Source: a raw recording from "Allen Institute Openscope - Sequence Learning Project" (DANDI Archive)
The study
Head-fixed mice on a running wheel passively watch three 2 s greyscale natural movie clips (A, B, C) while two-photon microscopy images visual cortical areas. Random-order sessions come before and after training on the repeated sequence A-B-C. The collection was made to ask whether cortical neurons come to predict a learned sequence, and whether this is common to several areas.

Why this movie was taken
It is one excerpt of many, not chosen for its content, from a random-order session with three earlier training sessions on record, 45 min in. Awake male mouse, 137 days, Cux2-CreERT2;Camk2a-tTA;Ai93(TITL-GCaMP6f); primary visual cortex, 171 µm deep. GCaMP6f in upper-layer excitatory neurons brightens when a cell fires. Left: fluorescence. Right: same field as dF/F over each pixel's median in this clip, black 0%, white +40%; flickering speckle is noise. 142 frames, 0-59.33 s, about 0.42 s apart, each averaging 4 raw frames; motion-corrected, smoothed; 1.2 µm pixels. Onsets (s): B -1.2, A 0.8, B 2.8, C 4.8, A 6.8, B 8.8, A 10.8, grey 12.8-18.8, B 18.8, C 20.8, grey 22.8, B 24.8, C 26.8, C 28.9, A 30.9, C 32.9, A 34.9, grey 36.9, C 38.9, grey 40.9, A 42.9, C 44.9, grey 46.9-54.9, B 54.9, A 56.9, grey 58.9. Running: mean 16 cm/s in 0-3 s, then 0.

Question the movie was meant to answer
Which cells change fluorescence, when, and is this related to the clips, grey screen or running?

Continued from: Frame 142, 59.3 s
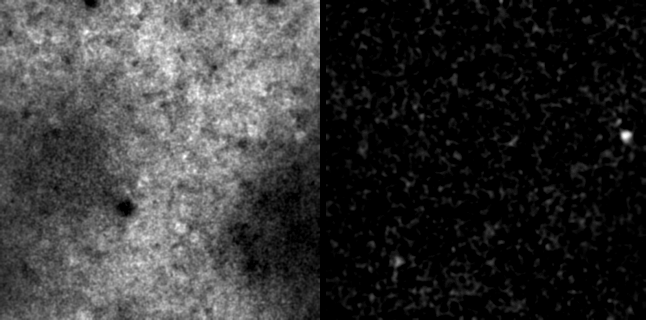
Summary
Layer 2/3 pyramidal neurons in V1 combine visual input with recurrent, feedback and arousal-related drive. GCaMP6f brightens when their spikes admit calcium, then fades as it clears; here a typical burst kept about a third of its peak after 0.4 s. Activity was sparse: a few scattered cells burst, then others took over. Several fired at fixed points in a clip on nearly every presentation, first while the mouse ran (0-3 s) and then while it sat still. On top of these came shared rises and falls of a few percent, largely neuropil, whose shape depended on the clip: up in the middle of B, small and early in C, low late in A. Bursts continued through grey, notably at 16-18.5 s and 49.7-54.7 s. The strongest single event was a central neuron at 28.6 s, whose dendrites lit up. Fine tissue structure stayed in register throughout, so depth shifts explain little of this.

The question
Largely answered for the clips. A triangular right-edge neuron fired 1.7-2.0 s into all seven As. Two lower-right neurons fired within about 0.6 s of A onset, one in seven As and one in at least six. A shadow-edge neuron fired 1.2-1.7 s into all six Bs; a top-edge neuron preceded or joined it in the last four. A bottom-edge neuron fired 1.4-1.5 s into six of seven Cs, and a weaker upper-left one 0.5-1.0 s into most Cs. Ten of 132 active spots had reliability of at least 80%, and none did after shuffling in time. Clip identity explained about 45% of the variance of the diffuse signal, against 11% by chance. Grey silenced none of this network, and a few cells fired mainly in grey. Running occurred once, and clip-locked firing did not need it. The excerpt cannot test learned prediction.

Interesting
1. A left-edge and a lower right-edge neuron fired strongly together in two long grey periods (15.6-18.5 and 53.4-54.3 s) and only weakly, if at all, during clips. A top neuron fired in five grey periods, at times carrying into the start of B. They could prefer a blank field, or share an internal drive. I am confident in the co-firing, but less so in grey preference with so few periods. Test all grey periods in the session, and compare with darkness and other uniform luminances.

2. The diffuse signal followed the clips here and, with a similar shape, in a PM field of another mouse, but not detectably in a V1 excerpt of this same mouse before training. Training could strengthen shared input, or state and clip order could differ. Confidence is low, with one excerpt before training. Compare clip-locked neuropil across whole sessions before and after training, with pupil size as a covariate.

3. A lower-left neuron fired near the onset of four of five Bs after running and at three of six clip-to-grey changes (13.0, 23.1, 59.3 s). It could signal abrupt scene or luminance change rather than content. Confidence is moderate to low. Present B after different preceding scenes and replace offsets with gradual fades.

